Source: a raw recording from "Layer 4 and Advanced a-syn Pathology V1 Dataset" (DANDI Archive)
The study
Alpha-synuclein preformed fibrils, which seed Lewy-like aggregates, were injected into mouse primary visual cortex (V1). Neuronal calcium was then imaged in vivo, in layer 4 (Scnn1a-Cre:GCaMP8s mice, 3-6 months later) and at an advanced stage (Thy1-jRGECO1a mice, 11-13 months).

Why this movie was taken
It is one of many runs collected to follow V1 activity after injection. Live Scnn1a-Cre:GCaMP8s mouse 1001, 6 months after injection; the file does not say whether it received fibrils or was a control. The run is labelled DG, read as drifting gratings; stimulus times are not stored. Two-photon imaging of GCaMP8s, mainly in layer 4 excitatory neurons, brighter when they fire; aggregates are not labelled. Left: fluorescence, fixed contrast. Right: dF/F of the same field against each pixel's 30th percentile in this clip, 0% (black) to +125% (white); fine speckle is noise, embossed edges are tissue motion. Excerpt of raw frames 354-953 of 1500 (10 Hz), 4 averaged per frame: 150 frames, 0.4 s apart, 0-59.6 s of clip time. Frames rigidly aligned and smoothed; bleaching uncorrected. Spatial scale and depth are not recorded; the picture may be rotated or mirrored. The excerpt was not chosen for its content and may be uneventful.

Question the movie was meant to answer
Which labelled cells, if any, change in calcium signal during the run, when, and how are any changes distributed across cells and time?

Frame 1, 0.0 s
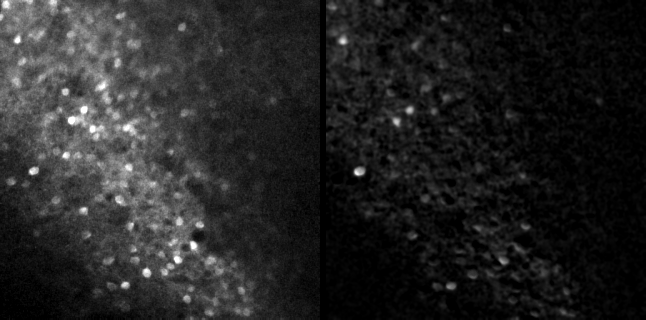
Layer 4 excitatory neurons of mouse V1 are firing sparsely here: a handful of somata carry raised calcium while most of their neighbours sit near baseline. These cells are the main cortical recipients of visual input from the thalamus, and they pass it on mostly to layer 2/3. When one spikes, calcium enters through voltage-gated channels and binds GCaMP8s, which rises quickly and decays over a few hundred milliseconds, so each 0.4 s frame merges spikes into an approximate firing level.

The labelled somata and surrounding neuropil form an oblique band flanked by dimmer tissue, probably because the imaging plane cuts layer 4 at an angle, though uneven expression could do the same. A round dark gap within the band is probably a vessel.

In dF/F, one soma at the band's margin is strongest, with a close pair within the band and another isolated cell also active; several others are weaker. Many somata bright in raw fluorescence barely register in dF/F, so their brightness reflects resting calcium or indicator level. Fine edges at the band's far end are partly tissue motion.

The run tests which cells respond, presumably to gratings, and whether together. Without stimulus times or treatment identity, neither visual drive nor synuclein pathology can be inferred from this frame.

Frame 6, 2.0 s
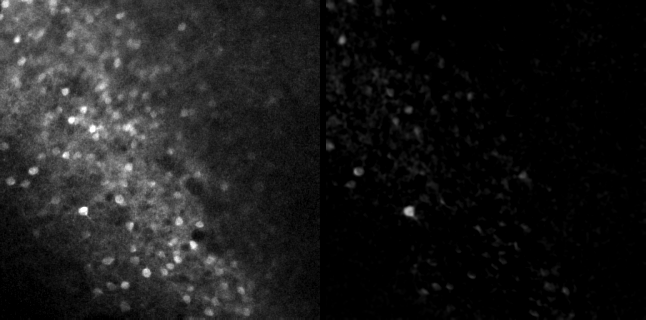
Activity is passing from one small set of layer 4 neurons to another rather than rising across the population. The marginal soma that led at the start falls mostly within 0.8 s, then holds at a lower level, and the close pair dims gradually over the full 2 s. GCaMP8s decays faster than that, so these cells are probably still spiking at declining rates.

Meanwhile a soma further along the same margin, silent in dF/F until 0.8 s, appears at 1.2 s and becomes the strongest cell by 1.6-2.0 s, with a short process, probably a proximal dendrite, also visible. Its build-up over several frames suggests a train of spikes. A nearby weakly active cell fades as it rises, but one coincidence does not show inhibition.

The diffuse signal between cells swells slightly around 0.4-0.8 s, then drops by 2.0 s. This could be shared axonal and dendritic input subsiding, but it extends into the dim flank, so out-of-focus light or a small focus shift may contribute.

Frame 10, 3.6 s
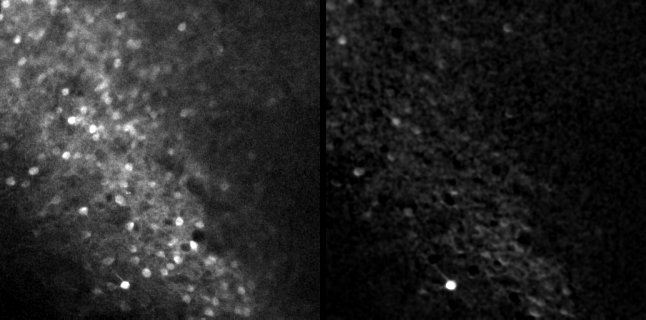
The strongest firing has moved again, to a third layer 4 neuron along the band's margin. This cell barely registers at 2.0 s, climbs clearly by 2.4 s and is at or near the display ceiling from 2.8 s on. With an indicator this fast, a plateau lasting over a second implies sustained or repeated spiking. A thin process, probably a dendrite, lights up with it, consistent with spikes propagating back from the soma. The previous leader holds until 2.4 s, then drops sharply by 2.8 s and lingers weakly, so the two overlap only briefly and nothing here shows that one drives the other.

At 3.6 s the neuropil brightens abruptly across the band, while several labelled somata stand out as dark holes. This fits calcium rising in fine dendrites and axons of layer 4 cells, perhaps from shared input too weak to make most somata fire. The dim flank rises slightly too, so scattered light or a focus shift may contribute, and one frame cannot show whether it lasts.

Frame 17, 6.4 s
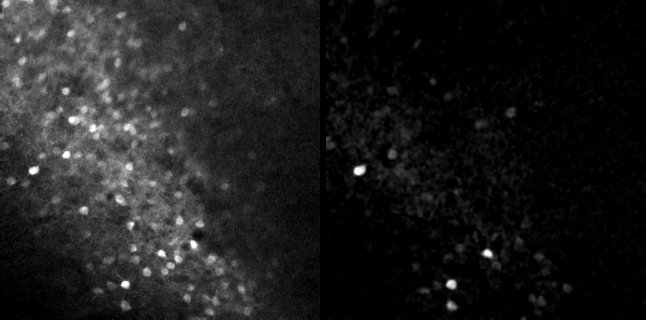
Layer 4 output becomes concentrated in a few strongly firing neurons just as the diffuse signal around them subsides. The third leader stays bright throughout, extending its probable spike train beyond 3 s. The marginal soma that led at 0 s, only weakly active through 4.8 s, jumps by 5.2 s, is near the display ceiling by 5.6 s and holds to 6.4 s. By 5.6 s a soma beside the third leader has also lit up, and a band neuron that has been building since 5.2 s goes from moderate to strong by 6.0 s. Firing now overlaps across separated cells, which could reflect shared drive or coincidence.

Before that, around 4.0-4.8 s, several other band somata rise modestly and then mostly fade, consistent with brief, weaker firing. The neuropil stays raised until 5.6 s, then falls by 6.0 s, lingering mainly in part of the band. That may be shared synaptic input ending, but the dim flank falls too, so scattered light or focus may contribute. The dark somatic holes at 3.6 s largely disappear by 4.8 s; their embossed edges suggest tissue movement contributed more than I allowed.

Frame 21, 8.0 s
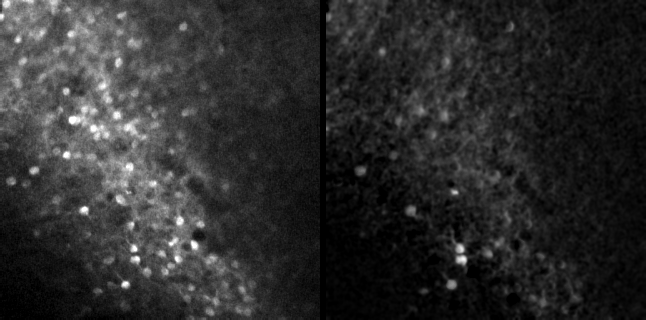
The neurons that dominated at 6.4 s are winding down as a different set takes over, while the diffuse signal rises again. The far marginal soma and the band neuron decline in steps from 6.8 s, and the third leader's companion is nearly gone by 7.6 s. These slopes outlast GCaMP8s decay, so firing is probably tapering rather than stopping. The third leader persists at reduced strength, making it the most sustained cell so far.

Another marginal soma, faint at 7.2 s, peaks at 7.6 s and is already weaker at 8.0 s, consistent with a short burst. An adjacent pair in the lower band then brightens abruptly at 8.0 s, possibly through shared input.

The neuropil swells from 7.2 s and is strongest at 8.0 s, when several upper-band somata rise weakly. That could be a new wave of shared input, but the dim flank rises too and dark holes reappear beside bright somata, so tissue or focus movement may contribute, perhaps even to the pair's sudden onset.

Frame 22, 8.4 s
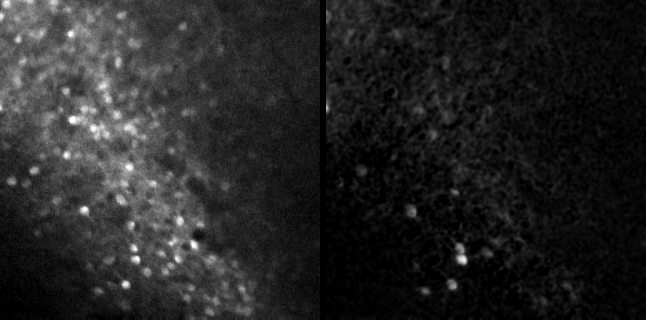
The shared rise in layer 4 drops by about half within one frame, while a few neurons in the lower band keep firing. The neuropil falls across the band and most weakly active upper-band somata fade with it, fast enough to be GCaMP8s decay after a brief common input stops. The dim flank darkens by a similar fraction, so scattered light probably carries part of the signal. The small tissue displacement seen at 8.0 s is still present and has not changed, so movement does not readily explain this drop.

The adjacent pair now separates: one soma stays bright while its partner dims clearly. With the tissue in the same position in both frames, that divergence favours real differences in spiking, and suggests the two cells fire at different rates even if one input started both. Two marginal somata hold most of their signal, another loses much of its own, and a small neighbour brightens slightly, too little to call a new response.

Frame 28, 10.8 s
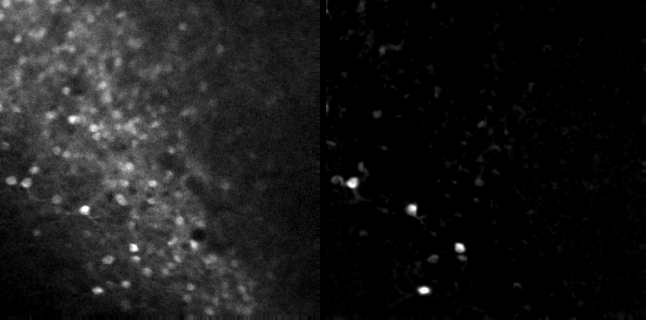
Layer 4 firing narrows again to a few strongly active neurons, and as it does so the tissue begins to move out of the original focal plane. A marginal soma already moderately active at 8.4 s jumps to the display ceiling at 9.2 s, with thin processes on both sides lighting up, probably dendrites invaded by back-propagating spikes. It holds to 9.6 s, then steps down without going silent, suggesting a burst followed by slower firing. The resting cells still match the original plane at 9.2-9.6 s, so this burst is not a focus effect.

The adjacent pair reverses roles: the brighter soma fades by 9.2 s, while its partner recovers at 9.6 s, before the shift, and dominates from 10.0 s. The recovery supports separate firing patterns, though its later strength may owe something to focus.

From 10.0 s the pattern of resting somata drifts, probably through axial brain movement, and by 10.8 s most of the change is complete. The vanishing neuropil and darkened somata therefore cannot be read simply as waning input. Two other marginal cells reach high signal meanwhile. One was already active in the original plane at 8.8 s; the other appears only from 10.4 s and may mainly have moved into view.

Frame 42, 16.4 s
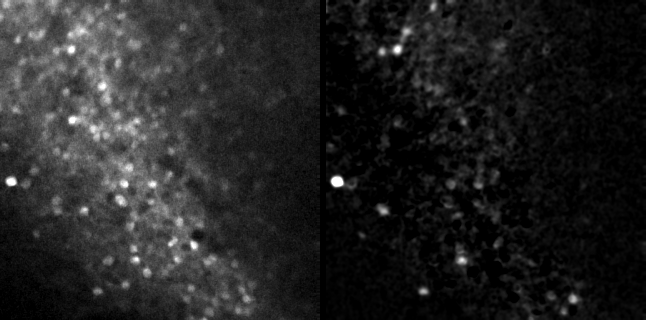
Layer 4 is seen mainly from a displaced focal plane through this interval, so part of the apparent change is tissue position rather than firing. The resting-soma pattern stays shifted to 16.4 s, easing partly at 14.0-14.4 s; many upper-band somata fall below baseline while others come into view. Axial shifts of several micrometres are a known problem in awake mice and alter fluorescence (PMC7318612).

Firing can still be read while the plane is steady. The outlying neuron at the far margin, weak beside its brighter neighbour at 10.8 s, reaches the display ceiling by 12.4-12.8 s, eases around 13.6-14.4 s and returns to the ceiling at 15.6-16.4 s as the neighbour fades. Two bouts of spiking over a raised baseline fit best. The lower-band pair both fire strongly at 12.8 s, then one becomes weak by 14.4 s while the other stays moderate and partly recovers, so they can be active together as well as apart. By 15.6 s an upper-band soma lights up strongly with an adjoining process, probably a dendrite, beside a weaker neighbour; the plane hardly moves during that rise, so new firing is likely.

Another marginal soma is bright at 11.6, 13.6 and 15.6 s but weaker between. Its dip at 14.4 s coincides with the partial return of the plane, so movement explains at least part of its apparent bursting.

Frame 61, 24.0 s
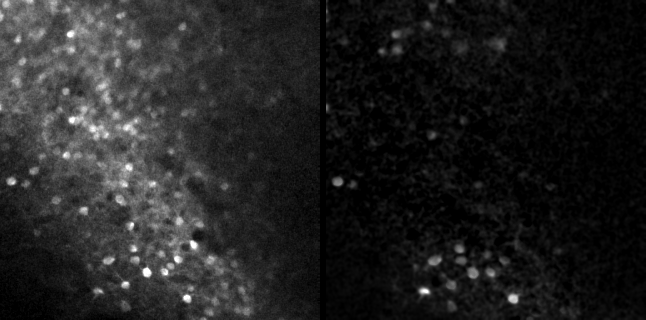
The original focal plane returns at 16.8 s, and layer 4 firing then gathers into a local cluster in the lower band while the upper-band response fades. One lower-band soma is at the display ceiling at 16.8-17.6 s and then weakens; a neighbour joins by 18.8 s, and two more are clear by 20.0 s. By 24.0 s about eight nearby cells are active at once, most at moderate strength, with a brighter newcomer at the cluster's edge. Shared thalamic input from one part of visual space, or local recurrent excitation, could produce this. The staggered onsets and quiet neuropil at 24.0 s argue against one common pulse or simple light scatter.

The outlying neuron stays near the ceiling until 20.0 s in the restored plane, so its signal reflects real firing, and it replaces the third leader as the most sustained cell. It drops by 20.8 s and rebounds at 21.6 and 23.2 s, both moments when the tissue slips partly back toward the displaced plane, so those rebounds may be movement. Part of the upper-band fading also accompanies the plane's return.

A marginal soma is bright at 16.4, 21.6 and 24.0 s but faint between. The first two coincide with the displaced plane, whereas at 24.0 s it brightens in the original one, so that response is probably firing.

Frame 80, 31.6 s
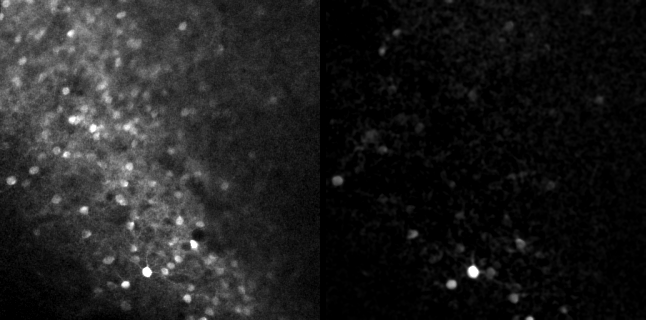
The lower-band cluster breaks up, and layer 4 output passes to single strongly firing members of it. Most of the cluster is still active at 25.2 s, when one soma briefly matches the cell at the cluster's edge; it weakens by 26.4 s and is largely quiet by 28.0 s. The tissue slips slightly toward the displaced plane at 25.2-26.0 s, so focus may exaggerate that brief peak. The edge cell outlasts it, near the display ceiling at 24.4-24.8 s and again at 26.4-27.6 s before tapering.

Two former members then fire much harder on their own. One, modest at 24.0 s, is near the display ceiling at 29.2-30.8 s with a process, probably a dendrite, lit beside it. Its neighbour stays weak to moderate until 30.8 s, then jumps by 31.2 s and reaches the ceiling with fine processes at 31.6 s, as the first dims. Cells active together can therefore peak separately, perhaps through different tuning or local inhibition, though neither is tested here.

Diffuse signal at 29.2 s is concentrated near the first cell and a marginal soma that joins it, which suggests local neurites. By 30.4 s it is gone while both somata stay active, so their firing does not depend on a raised background.

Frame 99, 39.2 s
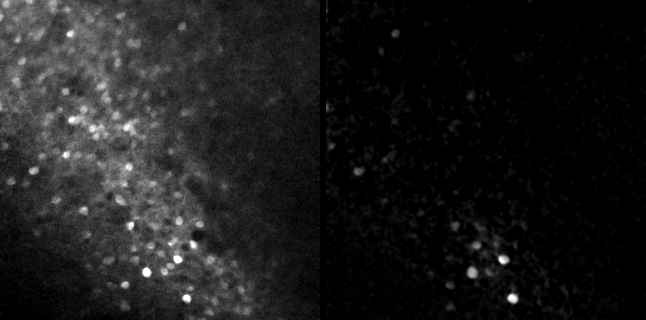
The lower-band leader keeps firing through this interval while other layer 4 neurons take turns around it. It stays at the display ceiling to 33.6 s, sags by 35.2 s, then partly recovers, so its spiking probably slows without stopping. Its bright neighbour peaks at 35.2 s with a process, probably a dendrite, while the leader is near its lowest. It then stays moderately active and rises again at 37.2 s together with the leader, so the two can peak separately or jointly.

Along the margin, one soma responds around 33.2-34.0 s as an adjacent one goes quiet; the second returns strongly at 36.8-38.0 s and is gone by 39.2 s. A farther marginal cell appears at 37.2 s and peaks at 37.6 s, and another flashes for one frame at 38.0 s. The embossed background at 37.2-38.0 s makes movement a possible contributor, above all to that one-frame flash, which coincides with a small focus displacement.

At 39.2 s diffuse signal collapses across most of the field, yet two lower-band somata become the brightest cells, with weaker neighbours and a local patch of neuropil. That confinement favours regional shared input or recurrent excitation over field-wide focus change, though the cells' own neurites could supply the glow.

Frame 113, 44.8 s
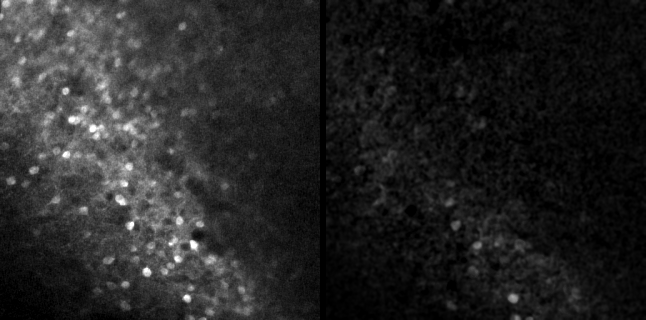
Layer 4 firing winds down from strong, concentrated activity to weak, scattered activity. The two somata that led at 39.2 s dip together at 40.0 s, when a small focus displacement recurs, and both recover by 40.8 s, so that dip may be movement. They then part ways: one is nearly quiet by 42.4 s, while the other declines more slowly and stays moderately active, probably a slowing spike train.

As they fade, a chain of marginal neurons becomes active by 41.2 s. The strongest of them hold to 42.0 s, alongside several moderate lower-band cells. Most of these drop together by 42.8 s, when nothing is near the display ceiling. The resting cells keep their pattern from 40.8 s onward, so this looks more like shared drive ending than a focus shift. One marginal soma active at 41.2-42.0 s is a dark hole at 44.8 s with reduced raw fluorescence; in a stable plane, that fits a pause in firing below a baseline raised by frequent activity.

Diffuse signal rises at 44.0-44.8 s, including in the dim flank, so scattered light probably contributes. Its extra strength in the lower band at 44.8 s, with several weakly active somata there, better fits local neurite calcium from shared input that evokes little somatic firing.

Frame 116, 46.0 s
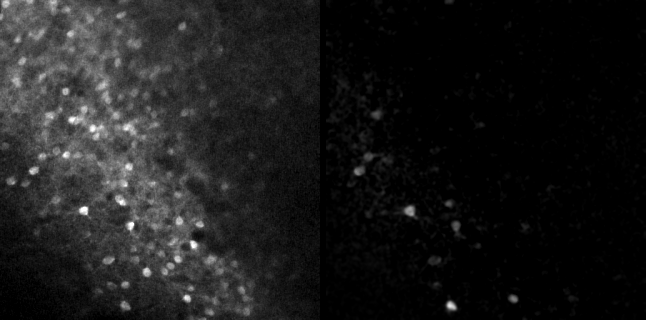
Layer 4 firing shifts from the lower band back to the margin, with strong responses in only a few cells. At 45.2 s two marginal somata jump from little or no signal to strong signal. One reaches near the display ceiling and both persist to 46.0 s, implying continued spiking; the other has a short process, probably a dendrite, lit with it. Farther along the margin, a third soma builds up over the same frames, with weaker neighbours joining by 45.6-46.0 s. The near-simultaneous onsets could reflect shared drive.

The soma with the process sits where the dark hole was at 44.8 s. Its return in place supports a real pause there, below a baseline raised by its frequent activity.

The lower-band neuropil patch weakens by about half at 45.2 s, and several somata there remain weakly active through 45.6 s, so the local input probably tapers rather than stopping at once. Diffuse signal then collapses field-wide at 46.0 s, flank included, so scattered light may contribute, but the marginal cells' signals do not depend on it.

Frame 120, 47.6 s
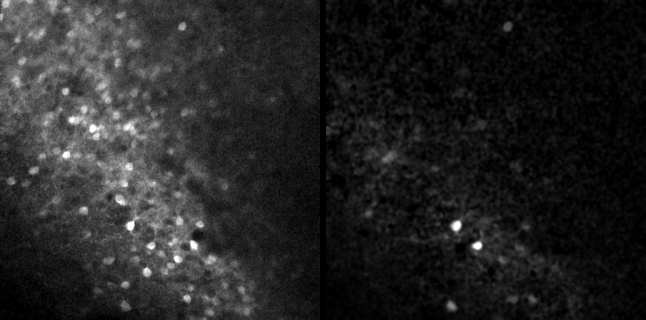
Layer 4 output converges on two neighbouring neurons at the lower-band margin as the previous leaders wind down. One, moderately active at 46.0 s, strengthens from 46.8 s. The other is barely detectable at 46.0 s and climbs steadily through 46.4-46.8 s. Both are near the display ceiling by 47.2-47.6 s, so each is probably firing an accelerating train. Their joint rise could reflect shared input or recurrent coupling, but overlap alone cannot distinguish these.

Thin processes running several soma widths from the first cell also light up, and a shorter one appears at the second by 47.6 s. These are probably dendrites invaded by back-propagating spikes, though synaptic calcium entry may add to the signal.

The soma with the short process at 46.0 s is quiet by 47.2 s, while the other strong marginal cell fades more slowly. Neuropil rises first in the band at 46.8 s, then also in the flank, where an isolated soma is clear at 47.6 s. Early restriction to the band favours shared local input, but the later spread could include scattered light or focus change.

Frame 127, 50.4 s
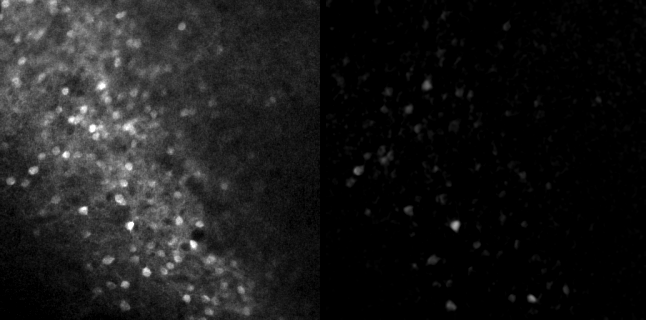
Layer 4 firing disperses from the two neighbouring leaders into many weaker responses along the margin and in the upper band. The pair stays near the display ceiling through 48.4 s, then separates: the second soma shrinks back from 48.8 s and is faint by 50.4 s, while the first declines more slowly and remains the strongest cell. Their joint rise but unequal decline suggests that any shared input was followed by different firing durations. The processes lit at 47.6-48.0 s are mostly lost by 48.8 s, as expected if weaker spiking drives less dendritic calcium.

By 49.6 s two somata farther along the margin are clearly active; one holds while the other fades by 50.4 s. An upper-band soma strengthens at 49.6-50.0 s, and a lower-margin cell peaks at 50.4 s.

Diffuse signal clears from the flank and lower band first, lingers in the upper band at 50.0 s, then vanishes. That order fits regional input ending at different times, though focus change could contribute to the final field-wide drop.

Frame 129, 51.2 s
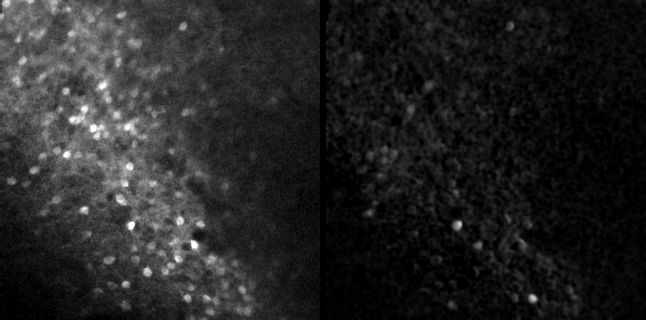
Layer 4 shifts from scattered somatic responses to a weak, widespread rise in diffuse signal, with only a few neurons still firing clearly. Neuropil brightens first in the upper band at 50.8 s, as a tight group of about four small somata there becomes clearer; the group persists at 51.2 s while a nearby marginal soma fades away and the brighter upper-band cell weakens. Shared local input is plausible at that first step.

By 51.2 s the glow reaches the flank, embossed outlines appear in the lower band, and the alignment shift grows, so tissue movement probably contributes much of this second step. If the mouse moved, arousal could also raise V1 activity, as known from other work, but behaviour is not recorded here.

The longer-lasting member of the earlier pair keeps firing. A lower-band soma dips at 50.8 s and then strengthens, and the isolated flank soma brightens. These compact signals suggest renewed spiking, though movement into focus could mimic such one-frame rises.

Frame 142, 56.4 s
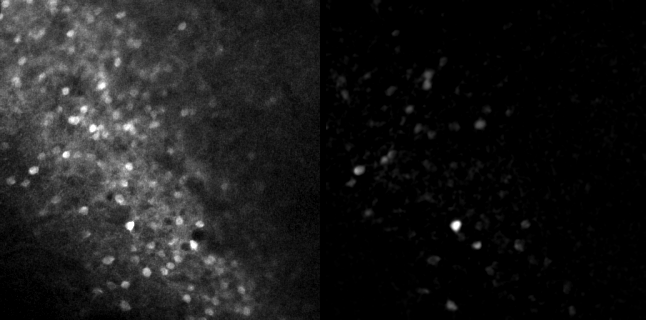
Layer 4 firing recruits a new group along the lower margin, then settles onto one dominant neuron. The two strongest somata at 51.2 s remain active through 52.8 s, supporting real spiking over a one-frame movement effect. One fades by 53.6 s; the other, the longer-lasting member of the pair that led at 47.2-48.4 s, climbs from 52.8 s, reaches the display ceiling by 54.4 s and stays there, probably a renewed, sustained spike train. Its former partner climbs with it, is near the ceiling at 54.0-55.6 s and falls sharply by 56.4 s. The same two neighbours have now peaked together twice, with the same one dropping out first. That suggests shared tuning or input, perhaps a connection, but different firing durations.

At 53.6 s two separated marginal somata light up strongly: one tapers over about 3 s, while the other persists more steadily. A third brightens briefly and is a dark hole by 55.6 s, more likely a pause than a focus shift, since the resting cells keep their pattern.

Diffuse signal rises at 52.8 s with embossed edges, implicating movement, and again at 55.6 s. Several upper-band somata active at 55.6 s outlast its collapse at 56.4 s, so their weak firing is not just scattered glow.

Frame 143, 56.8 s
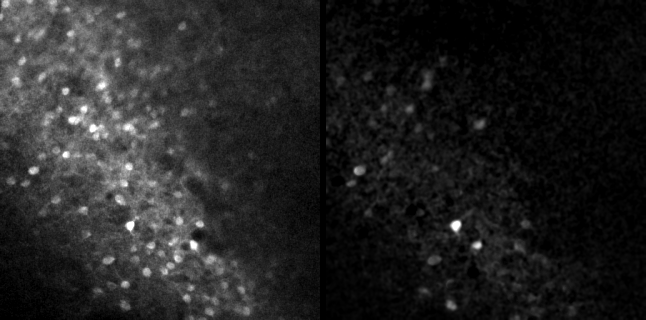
The dominant layer 4 neuron keeps firing hard while diffuse calcium returns around it and its partner rebounds. Its soma stays at the display ceiling, extending the probable spike train to about 2.4 s, and a thin oblique process now shows beside it. This is probably a dendrite carrying calcium from back-propagating spikes or synaptic input, although the general rise may simply lift it into view. The partner, which had fallen by 56.4 s, nearly doubles its signal in one frame, more than the neuropil around it, so renewed spiking is likely. A lower-margin soma strengthens modestly, and a marginal cell farther along holds its signal.

The neuropil rises more in the band than in the flank, which favours calcium in layer 4 neurites and perhaps shared input. The weakly active upper-band somata hold about the same signal above their surroundings, so this rise brings little extra somatic firing there. Some resting somata appear as dark holes; they may simply lack the surrounding increase.

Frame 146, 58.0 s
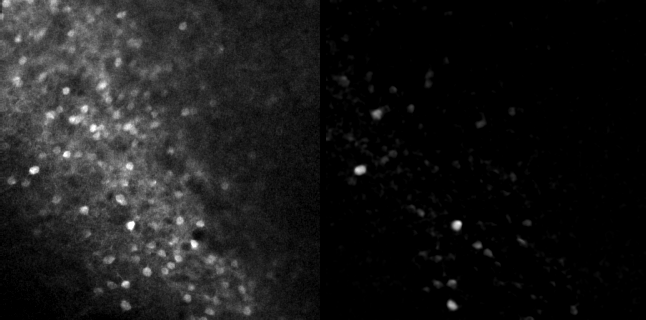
Layer 4 firing narrows to a few neurons as the diffuse calcium subsides. The dominant cell stays at the display ceiling through 57.6 s and sags by about a quarter at 58.0 s, extending its probable spike train beyond 3 s. Its oblique process is lost by 57.2 s while the soma remains bright, so the general rise probably helped make it visible at 56.8 s. The persistent marginal neuron strengthens by 57.2-57.6 s, suggesting faster spiking, while the partner beside the dominant neuron steps down to a weak signal. This again shows separate firing durations.

In the upper band, a soma emerges faintly at 57.2 s, is clear by 57.6 s and persists as the glow disappears, consistent with a new response. The neuropil ebbs first, then collapses at 58.0 s across band and flank. Waning shared input may contribute, but thin crescents at cell edges implicate tissue movement in that last step, so somata fading then, the dominant one included, need not have slowed their firing.

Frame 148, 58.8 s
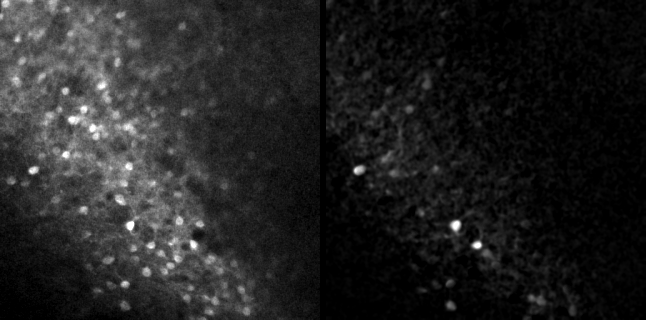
Layer 4 firing draws in the dominant neuron's partner again while responses elsewhere decline. The dominant cell is back at the display ceiling by 58.8 s after its brief sag, stretching its probable spike train past 4 s, and a faint process, probably a dendrite, shows beside it again. The partner is weak at 58.0 s, moderate by 58.4 s and at the ceiling by 58.8 s. This is the third time the two have been near the ceiling together, after 47.2-48.4 and 54.0-55.6 s. That fits shared input or recurrent excitation better than chance overlap, though one frame cannot show whether this rise lasts. The persistent marginal neuron keeps firing strongly.

The upper-band soma weakens by 58.4 s and is faint by 58.8 s, making its response brief, and the lower-margin soma also steps down. Diffuse calcium returns first mainly in the upper band, then along the whole band, with little in the flank. This favours layer 4 neurites over field-wide scatter, but a larger alignment shift at 58.8 s means movement could affect both the glow and the fading somata.

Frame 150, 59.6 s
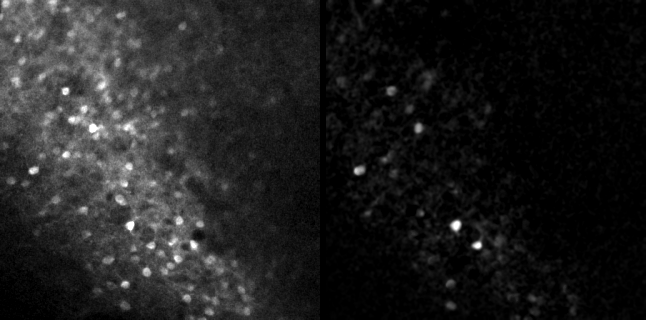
Layer 4 firing stays concentrated in the dominant neuron and its partner while two upper-band cells join. Both leaders hold at the display ceiling to 59.6 s. The partner's persistence over three frames makes sustained spiking more likely than a single brief burst or a movement effect, and the dominant cell's probable train now exceeds 5 s with only a brief sag. Thin processes near the dominant soma at 59.2 s and a curved one rising from the partner are probably dendrites carrying spike-evoked or synaptic calcium. The persistent marginal neuron, the same cell that led at 0 s, remains strong but eases slightly.

In the upper band, one soma appears at 59.2 s and strengthens by 59.6 s, and a second follows the same course more weakly. Both also brighten in raw fluorescence as the surrounding glow subsides, so scattered light does not explain them; new firing is likely, although movement into focus could contribute. The clip ends as it began, with sparse firing whose members keep changing, although some cells return. Without stimulus times, visual drive and spontaneous activity cannot be separated.

